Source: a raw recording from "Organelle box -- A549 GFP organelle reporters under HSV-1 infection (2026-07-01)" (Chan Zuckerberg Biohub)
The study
Live A549 human lung adenocarcinoma cells, each well carrying one GFP-tagged organelle marker, are filmed uninfected or infected with mCherry-tagged herpes simplex virus 1 (HSV-1) at MOI 3, on a spinning-disk confocal.

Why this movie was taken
It is one field of the uninfected control well A1 (9 fields filmed), for comparison with infected well B1 (16 fields); fields of one well may overlap. Nobody chose it for what it shows. Four panels of one field: top left, GFP-tagged NPM1, a nucleolus marker (maximum projection, which may not span the cells' whole depth); top right, label-free phase reconstructed from brightfield, one plane; bottom left, the virus's mCherry channel, which reports infected cells, one plane; bottom right, Hoechst (DNA), one plane. There are 7 frames, at 0, 3, 6, 9, 12, 15 and 18 h after virus was added to the infected wells; this well got none. Scale 0.351 µm per pixel. Fluorescence is reduced in size, with fixed contrast and gamma 0.7; the brightest parts can saturate. Bleaching, drift and focus are not corrected. Cells can move, divide or detach unseen between frames.

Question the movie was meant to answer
Without virus, what do the NPM1 signal, the nuclei and the cells look like over 18 h, and does anything change?

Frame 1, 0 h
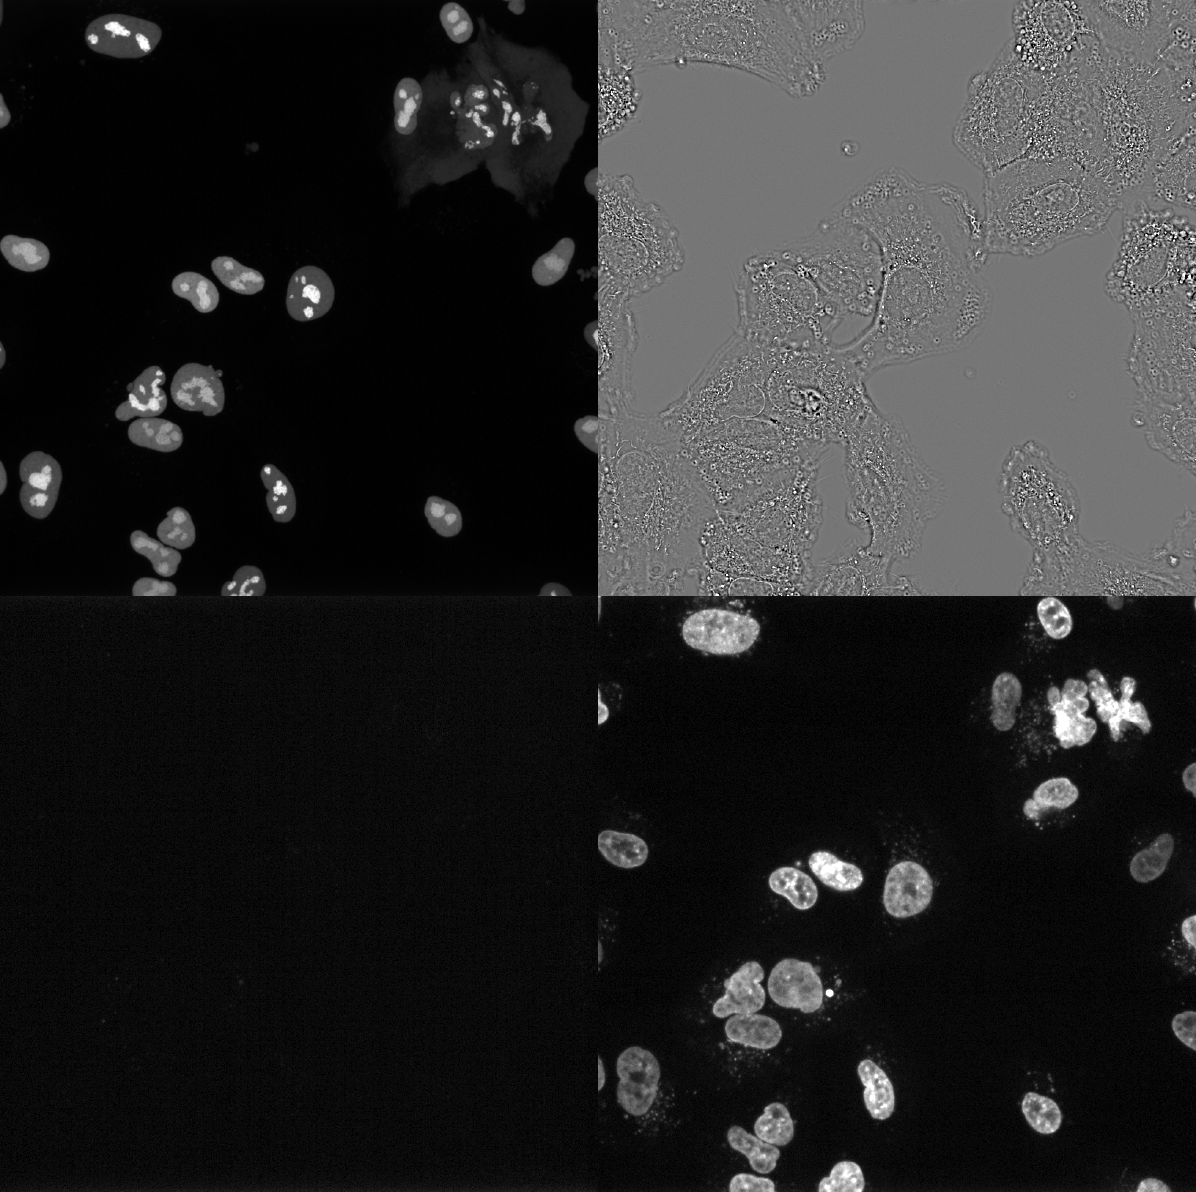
These A549 cells form flat epithelial islands with bare substrate between them. Each nucleus holds several nucleoli, the condensates where ribosomal RNA is made and ribosomal subunits are assembled. NPM1 helps build their outer granular region and exchanges continually with the nucleoplasm, so its distribution is known to shift with ribosome production, stress and mitosis. HSV-1 is known to remodel nuclei and nucleoli; this virus-free well shows how much they change without it.

At the start, most labelled nuclei keep NPM1 in compact, bright nucleoli over a dimmer nucleoplasmic pool. Nucleolar number, shape and brightness vary between cells, and one nucleus with clear Hoechst staining below the upper-right pair has almost no GFP, so it probably expresses little tagged protein. The mCherry channel is essentially dark, as expected without virus.

The population is not uniformly normal. Several nuclei are lobed or budded, and two adjacent upper-right cells have bright, deeply lobed DNA, fragmented NPM1 and a faint NPM1 haze throughout their spread cytoplasm. Release of NPM1 into the cytoplasm fits nuclear-envelope breakdown, so this may be a sister pair leaving an abnormal mitosis; a damaged envelope is another possibility. Either way, infection is not needed to produce irregular nuclei here.

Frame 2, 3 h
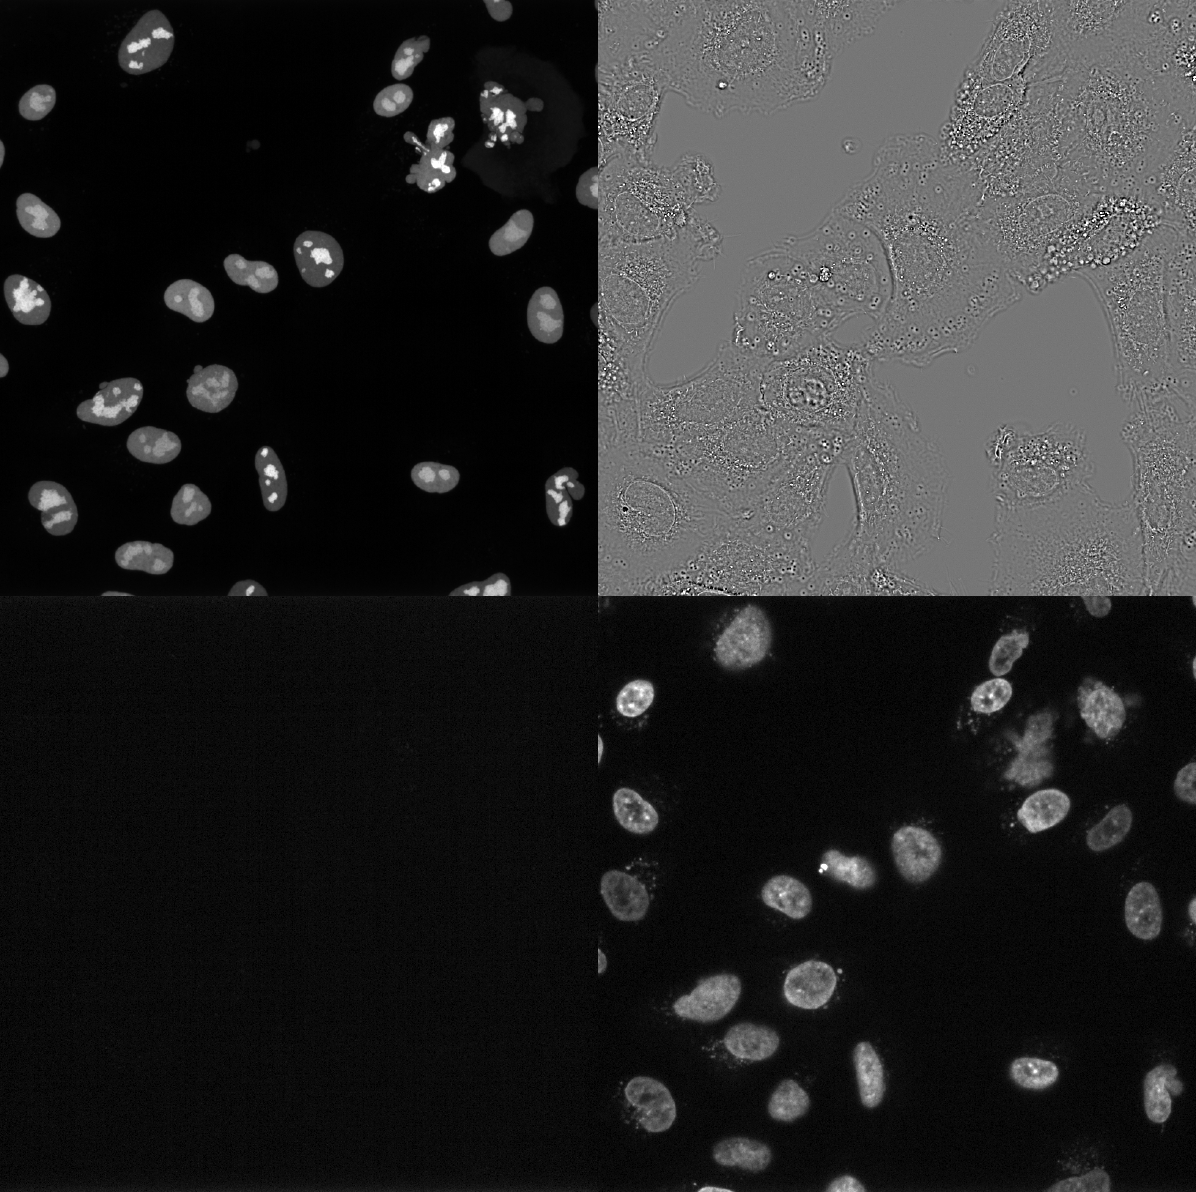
The two abnormal upper-right cells are recovering their nuclear organisation. If the two irregular nuclei now there are the same pair, one has moved apart and lost its cytoplasmic NPM1 haze, while the other has become more compact and keeps only a weak haze around it. NPM1 now sits in larger, brighter nucleoli inside both, and their DNA is less intensely stained. That sequence fits resealed envelopes, nuclear re-import and nucleolar regrowth after a faulty mitosis, and strengthens that reading, though repair of a ruptured interphase envelope could look similar. Lobes remain, so the shape defect outlasts the leak. The Hoechst dimming is weaker evidence for chromatin decondensation, because many nuclei dimmed and the more lobed one is blurred in this single plane.

Elsewhere, cells crawl and reshape their contacts, and nuclei shift and turn with them. Most keep distinct nucleoli, and the nearly GFP-negative nucleus remains so. mCherry stays dark.

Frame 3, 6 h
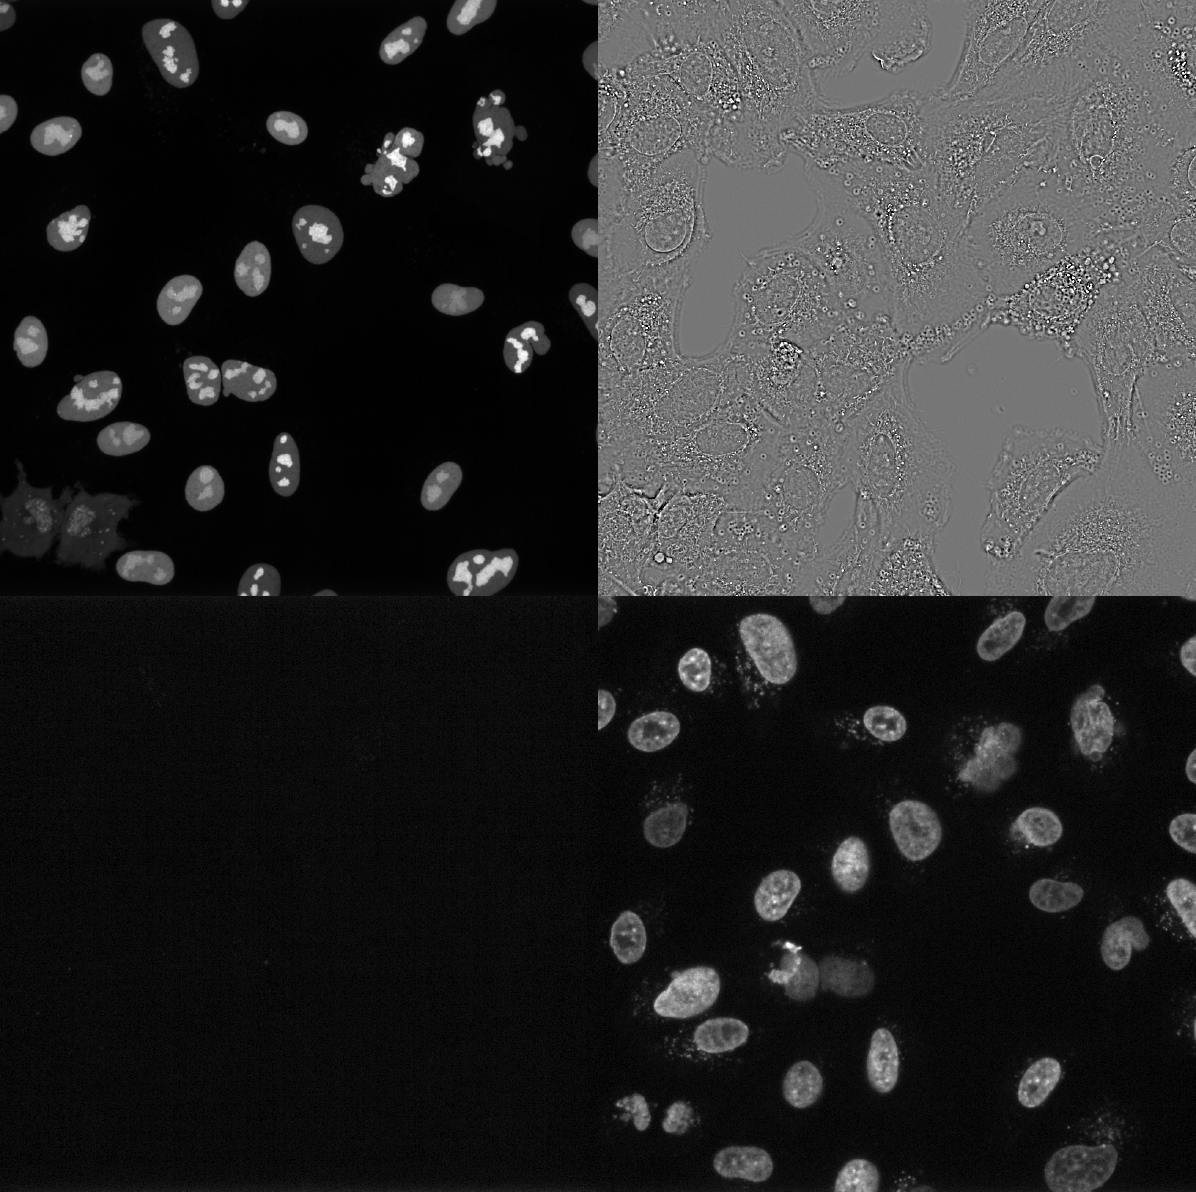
A cell at the lower left has divided, and its daughters are still rebuilding their nuclei. Where one interphase nucleus sat at 3 h, two neighbouring cells now hold small, irregular Hoechst masses, with granular NPM1 on them and a haze and small foci through the cytoplasm. In mitosis nucleoli are known to disassemble as rRNA synthesis stops; NPM1 then re-enters and gathers at prenucleolar bodies, so this is probably telophase or very early G1, with the foci resembling nucleolus-derived foci.

Two abutting central nuclei with several distinct nucleoli replace a rounder one, perhaps an earlier division with nucleoli already re-formed, or a binucleate cell. Against them lies a granular round body without NPM1 that now carries intensely Hoechst-stained, crescent-like fragments. It is probably the condensed DNA of a dead cell, perhaps engulfed by a neighbour, so some death occurs here without virus.

The upper-right abnormal pair has finished re-import: the remaining haze is gone, yet lobes and buds persist. The lower-left pair's similar haze supports their mitotic origin. Elsewhere nucleoli persist while cells migrate into open gaps, and mCherry stays dark.

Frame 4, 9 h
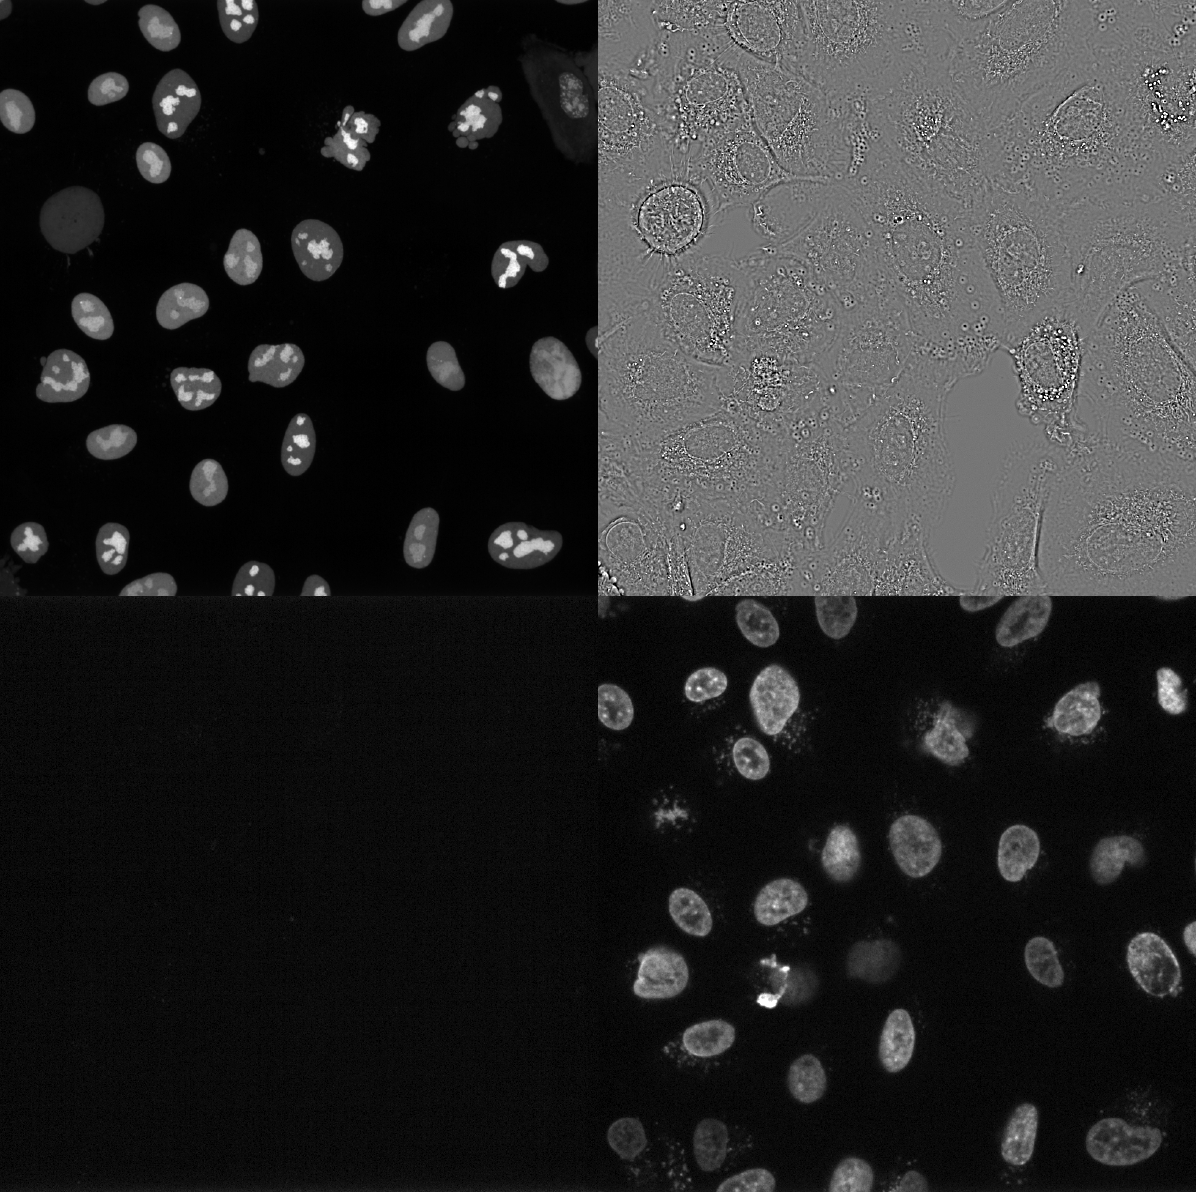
Two stages of the mitotic nucleolar cycle are now visible without virus. A cell at the left edge of the island has rounded up and entered mitosis. Its nucleoli are gone, NPM1 fills the whole cell evenly, and Hoechst marks a condensed, ragged chromosome mass, so it is probably in prometaphase or metaphase. Thin retraction fibres still tether it to the substrate. It is probably the cell that held a large bright nucleolus here at 6 h. Known mitotic shutdown of rRNA synthesis, with CDK1 phosphorylation of NPM1, would explain the dispersal.

The lower-left daughters appear to have finished rebuilding: two compact nuclei now hold bright nucleoli and have lost the cytoplasmic haze, so recovery took under 3 h. Another cell at the upper-right edge shows that earlier state, with granular NPM1 and haze, probably telophase or early G1.

The central pair has separated, favouring sister cells over one binucleate cell. The upper-right pair stays lobed. Spreading cells have nearly closed the left gap, and mCherry remains dark.

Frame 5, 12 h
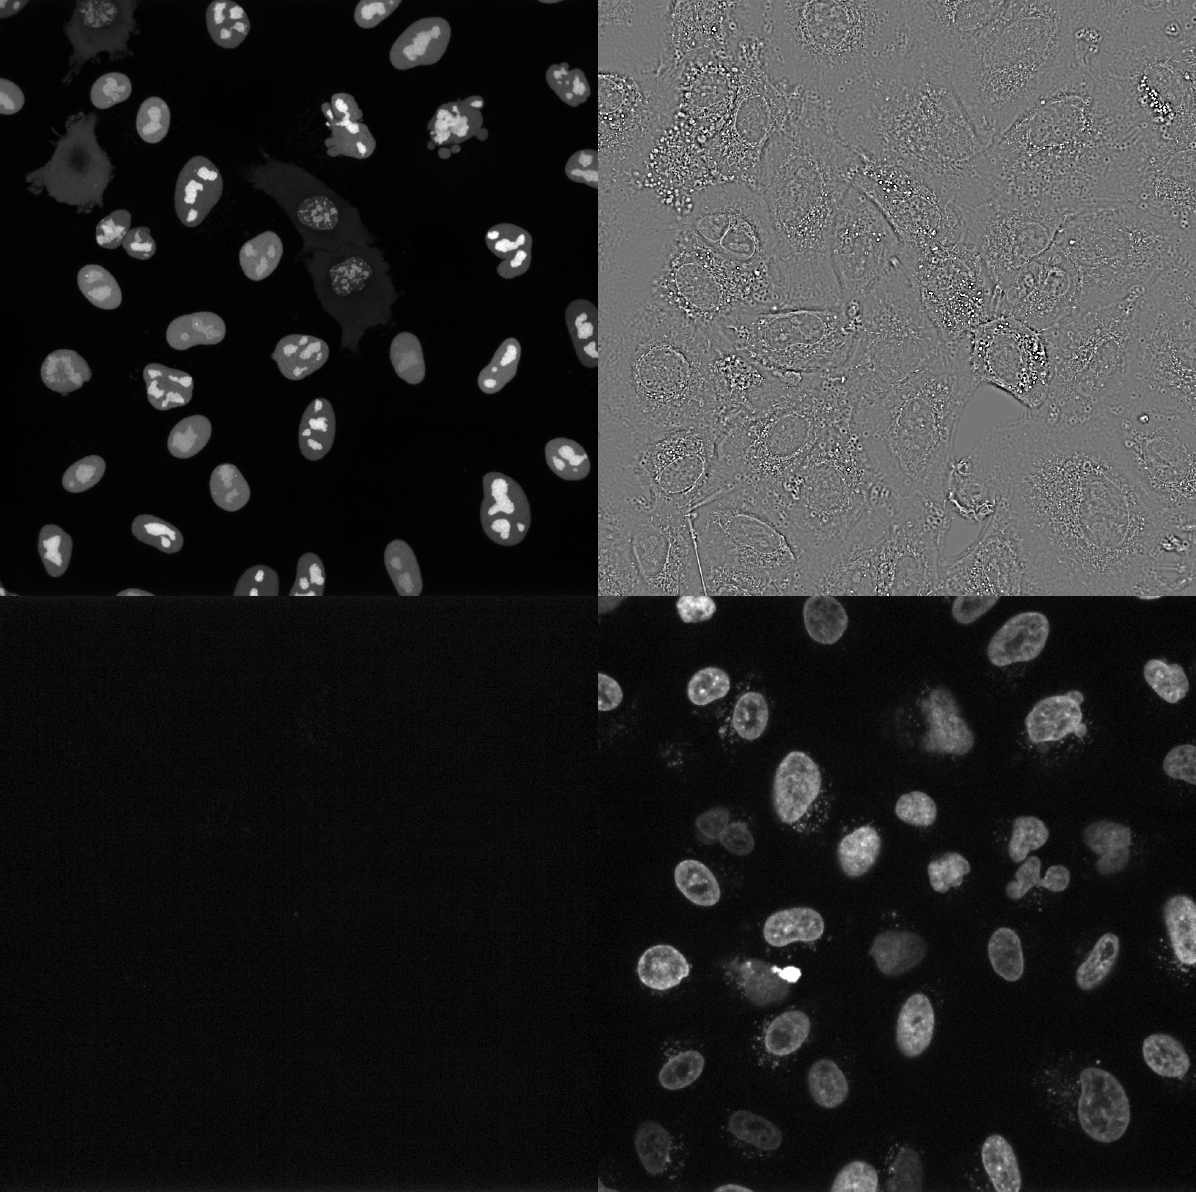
Dividing cells are rebuilding nuclei in several places, not always cleanly. The central cell with a large clustered nucleolus at 9 h has been replaced by two neighbours, each with granular NPM1 in the nucleus and a haze through spread cytoplasm, so these are probably sisters in early G1. A cell at the upper-left border shows the same granular NPM1 and haze around bright Hoechst, probably another early-G1 cell. The upper-right-edge cell seen in that state at 9 h now appears to have bright nucleoli and no haze, again recovering in under 3 h.

The left-edge mitosis may have gone wrong. Two small touching nuclei with re-formed nucleoli lie nearby in smooth cytoplasm, while an adjacent vesicle-filled cell carries NPM1 as diffuse and as bright as in the mitotic cell, but no clear Hoechst-stained nucleus. A guess is that one daughter took both nuclei, leaving the other with none to import NPM1; a separate dying cell is possible.

The nearly GFP-negative nucleus is replaced by two neighbours that appear to lie in separate cells, so it probably divided. One nucleus is bean-shaped and the other has lobes joined by a thin neck, suggesting faulty segregation. mCherry stays dark, so these defects belong to the uninfected baseline.

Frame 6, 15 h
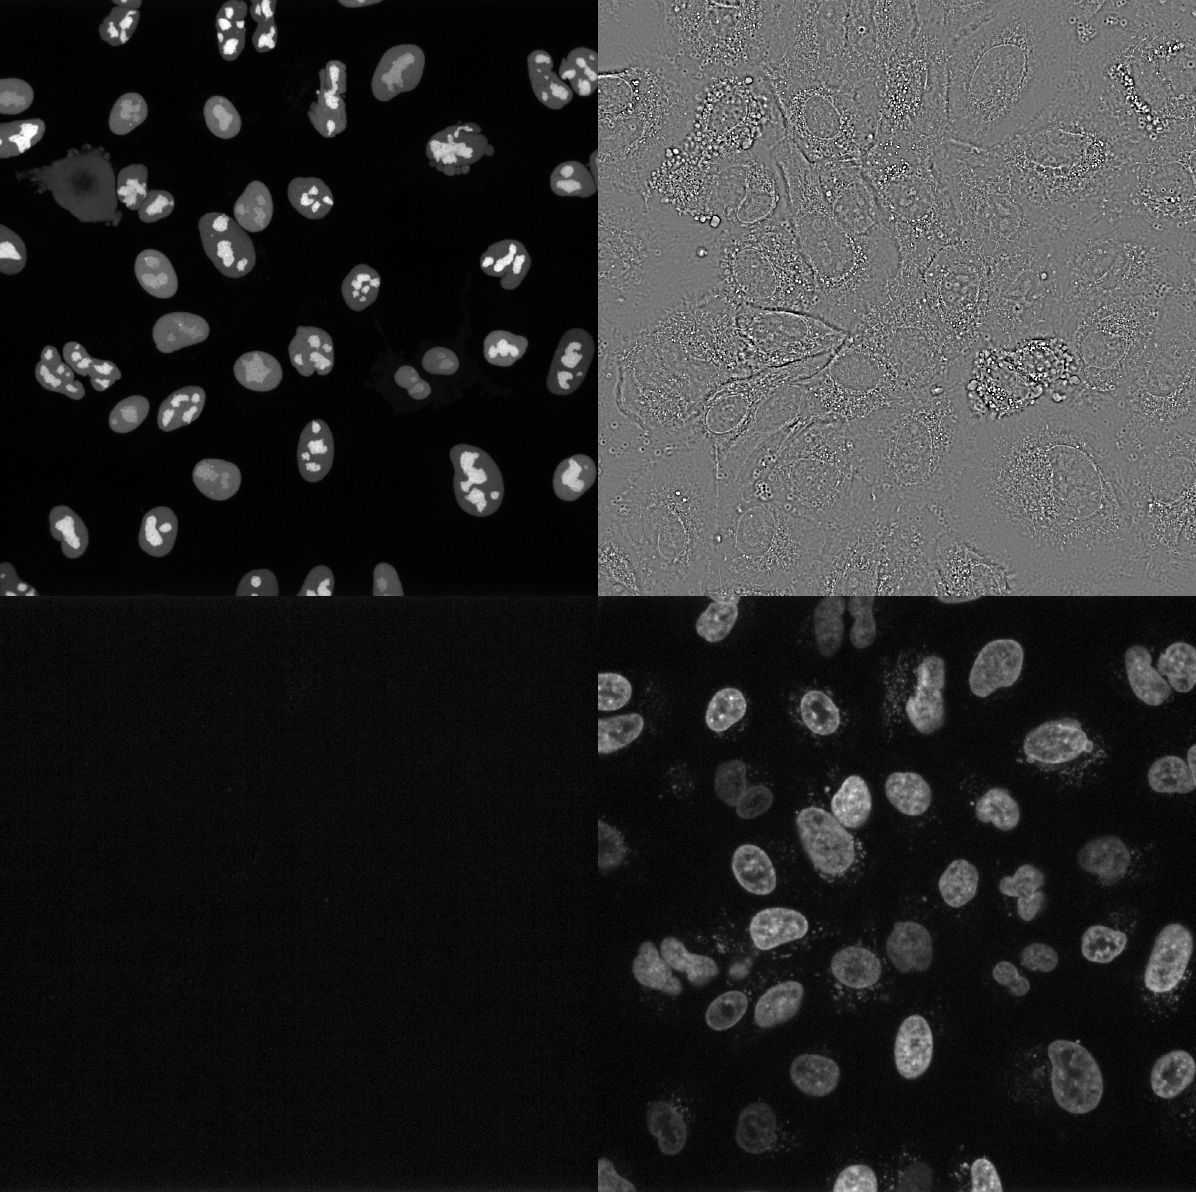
Nuclear rebuilding continues, and each lineage keeps its own degree of error. The central sisters completed early G1: the haze has left their cytoplasm and NPM1 sits in compact bright nucleoli, again within 3 h. A left-side nucleus has become two lobed nuclei with distinct nucleoli. At 12 h its nucleolar NPM1 was ragged and only about twice as bright as its nucleoplasm, against about three times at 9 h, so it was probably then in late G2 or prophase, already dismantling its nucleoli. Near the top border a large nucleus has given way to two with bright nucleoli and no haze, perhaps a whole mitosis unseen between frames, unless one moved in from outside.

Right of centre, one nucleus is replaced by two of about half its area, one of them bilobed, in a faint shared haze. This is probably another recent mitosis; the bilobed nucleus may be misshapen or still expanding.

The cell without a clear nucleus still holds diffuse NPM1, while mitotic cells cleared theirs in one interval. Its persistence as a spread, vesicle-rich cell favours an anucleate daughter, although slow death remains possible. The two GFP-negative nuclei have moved apart, one still lobed, which favours faulty segregation over death by fragmentation. The intensely Hoechst-stained remains beside the central cell are gone. mCherry stays dark, and the upper-right pair remains misshapen.

